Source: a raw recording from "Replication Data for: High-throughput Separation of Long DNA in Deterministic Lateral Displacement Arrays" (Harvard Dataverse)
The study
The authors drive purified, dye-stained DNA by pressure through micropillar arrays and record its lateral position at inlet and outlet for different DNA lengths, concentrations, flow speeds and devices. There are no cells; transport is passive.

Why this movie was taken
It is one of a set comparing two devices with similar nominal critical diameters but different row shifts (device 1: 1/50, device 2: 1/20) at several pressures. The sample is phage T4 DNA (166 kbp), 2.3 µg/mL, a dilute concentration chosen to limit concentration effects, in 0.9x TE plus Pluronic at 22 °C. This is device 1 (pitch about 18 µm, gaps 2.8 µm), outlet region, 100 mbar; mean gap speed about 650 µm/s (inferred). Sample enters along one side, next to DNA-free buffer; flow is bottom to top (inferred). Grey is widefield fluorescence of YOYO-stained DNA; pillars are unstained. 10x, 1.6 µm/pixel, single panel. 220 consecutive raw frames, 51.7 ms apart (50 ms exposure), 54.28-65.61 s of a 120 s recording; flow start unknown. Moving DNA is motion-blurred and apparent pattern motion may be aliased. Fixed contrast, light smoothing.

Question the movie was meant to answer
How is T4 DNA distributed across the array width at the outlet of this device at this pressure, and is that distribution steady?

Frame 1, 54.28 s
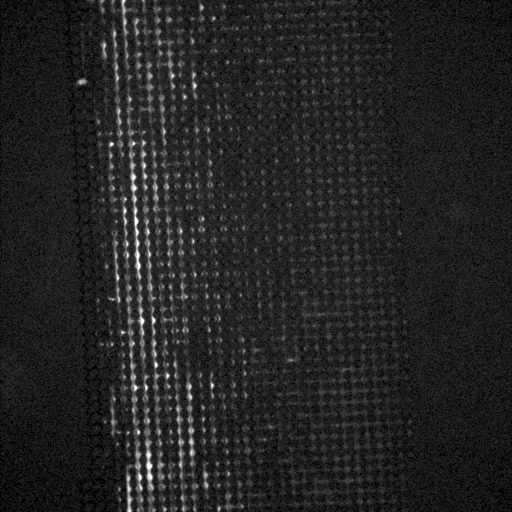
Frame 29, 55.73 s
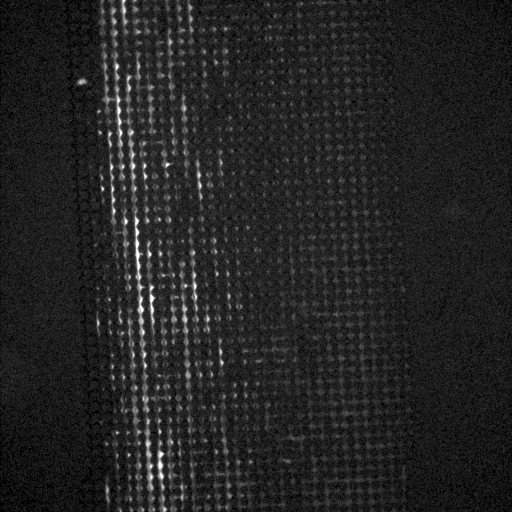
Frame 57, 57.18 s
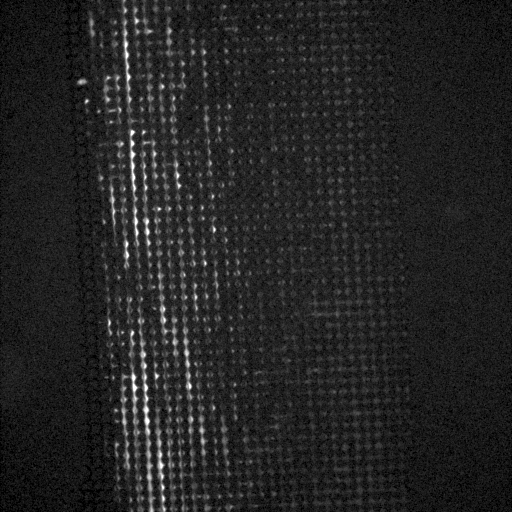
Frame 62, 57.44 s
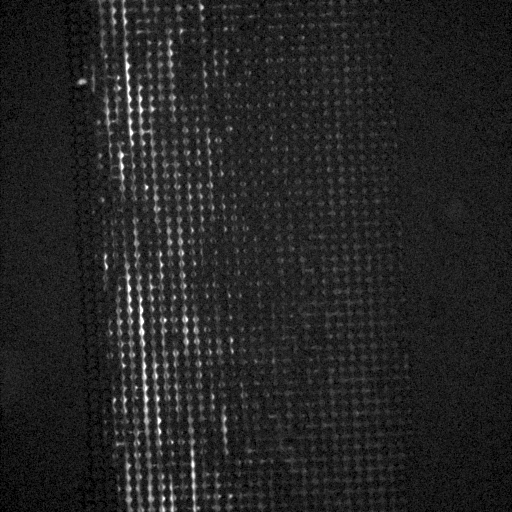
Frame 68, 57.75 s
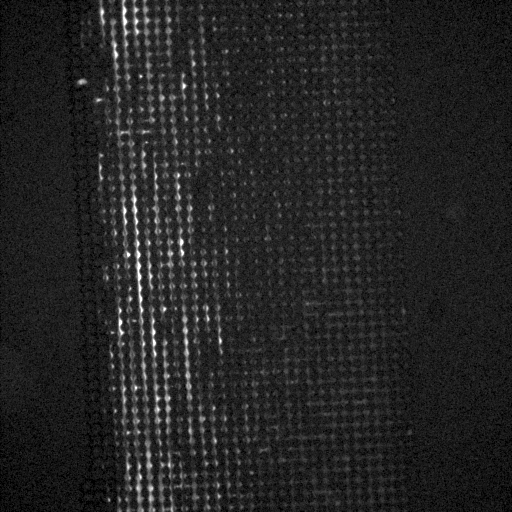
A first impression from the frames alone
Cross-links and file ends recur at one pillar row across several lanes. Seen: cross-links, or ends of bright files, lie at what looks like the same row at about 57.18, 57.49-57.80, 60.75, 61.21-61.37, 62.66-62.71, 63.33 and 65.20 s, in different lanes each time. The notes describe single favoured pillars. A whole row suggests a shared cause. Inference: a slightly irregular row (mask stitching, altered gap or row offset) could make DNA drape between pillars there. This would be a local perturbation of the sorting geometry, able to stretch molecules or delay groups across lanes together. Row identity was judged by eye from contact sheets.

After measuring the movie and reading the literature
Recurring DNA bridging sites in one sorting array
In one DNA-sorting pillar array, long DNA keeps draping sideways between pillars at some of the same places in three recordings at different pressures, but these places form a patch about six rows deep rather than one clearly faulty row, and the cause was not imaged.

The cause comes first because it is missing: no brightfield or SEM image of this field exists here, so whether a pillar, gap or row is irregular is untested. What follows is about where DNA bridges form.

T4 DNA is long enough to lie across several pillars, and in this sorter it sometimes drapes sideways through the quiet gap between rows, linking neighbouring lanes. The first reader thought these links, and the ends of bright files, kept returning to one row.

The links are real and visible in single frames. I fitted the pillar lattice and measured 168 gaps in 220 frames. Six of 21 rows hold 54% of event-frames, at 8.8% per gap-frame against 3.0% elsewhere (p=0.008, width chosen after looking).

The reader's eye was partly right about the row. Rows -12 and -11 carry the strongest link in 10 of 17 checked frames, and each has a link in 140 of 220 frames, more than any other row. Row-to-row variance is also above chance in this movie (p=0.002-0.026). But no single row passes the maximum test (p=0.08-0.14), the other two movies do not support it (p=0.18-0.48), only half the columns are raised, and row -10 is raised in as many columns. A whole-row effect below about 15% added events would have been missed. A slanted patch fits at 100 and 200 mbar but not significantly at 500 mbar (p=0.0105, 0.008, 0.0745). File breaks, lane continuity and same-row synchrony show nothing special, so delayed groups are not supported.

Individual gaps do recur. Of the top 18, 13 recur at 200 mbar and 10 at 500 mbar, where rolled maps share at most 8; transient signal alone gives 13 and 11 against at most 4 and 5. Seven to nine are shared by all three. Hot gaps hold signal longer than other gaps of the same columns at 100 and 200 mbar (6 of 6 columns each), but not at 500 mbar (0.21 against 0.20).

The best explanation is ordinary: fixed imperfections or deposits in this one array favour draping at particular gaps (about 70%). My geometry proxies share light with the DNA and prove nothing alone. Averaging could turn fixed optics into sites; transient maps and single frames argue against that as the sole cause. The stuck border spot may contribute on the left.

The source paper, the nearest one opened, already describes DNA spanning pillars and stretched perpendicular to flow. What is left is that bridging recurs at some of the same gaps in one array: modest interest, with no shown effect on sorting.

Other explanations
1. One irregular row (-12 or -11): about 12%. For: those rows lead at the reader's times and over the movie (10 of 17 frames; 140 of 220 frames each), row variance p=0.002-0.026 in the main movie. Against: row maximum p=0.08-0.14; other movies p=0.18-0.48; half of columns only; no synchrony; no row offset in apparent pillar position.
2. Influence of the stuck border spot or left wall: about 8% as main cause. The band trends towards the spot. Against: sites in columns 3..15 also repeat (mean map rho 0.81 and 0.65), although more weakly for transient signal alone in rows -20..0 (0.35 and 0.27 against null maximum 0.12 and 0.16).
3. Optics (defocus, tilt, sampling): about 5% as sole cause. It may set part of the mean map, and probably the raised bottom rows. Transient-only maps still repeat and bridges are visible in single frames. But optics fixed to the field could also scale transient signal, so a contribution is not excluded.
4. Viscoelastic waves: about 3%. Sites stay put and neighbours are uncorrelated.
5. Permanently bound DNA: about 2%. Autocorrelation 0.04 by 10 frames. Transient capture on residue belongs to the main explanation.

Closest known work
Nearest: PMC9611613 (source, opened): same device and DNA, reports DNA spanning pillars and stretched perpendicular to flow; left as new is only that bridging recurs at some of the same gaps of one array at three pressures. 
PMC10893274 (opened, keyword passages): waves, dead zones, DNA collecting upstream of pillars and shedding; a caption mentions visible fabrication defects; does not map events to defects in the passages read. 
PMC10603618 (opened, keyword passages): vortex pairs and waves in pillar arrays at high Deborah number; collective, not a site map. 
PMC5827740 (abstract only): viscoelastic fluid changes DLD critical size. 
Other searches found nothing closer.

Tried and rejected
Single-row effect: maximum test not significant, row variance significant in the main movie only; synthetic control sets sensitivity at 15% added events. File ends, lane continuity, same-row synchrony: no feature. Row periodicity: none beyond lag 1. Pillar-centre brightness as sign of lifted pillars: rho 0.02. First registration of the 500 mbar movie locked onto a wrong shift (-12,-23 px) and gave false non-replication; redone on the debris and DNA-free edge, (-1.5,-1.0) px, r=0.89. A check stopped at a print error; the rest was rerun in a check. Last row 22 excluded (image edge). Raw 40-level thresholds are not comparable between movies, so overlap was repeated by rank and per-movie percentile. 
Averaging and excerpting: the maps average 220 frames, which could turn fixed blur or background into sites; transient-only and per-movie percentile maps still repeat and single frames show bridges. The excerpt covers 11.3 s of 120 s, so stability beyond it is unknown. Motion blur of 50 ms hides events shorter than a frame.

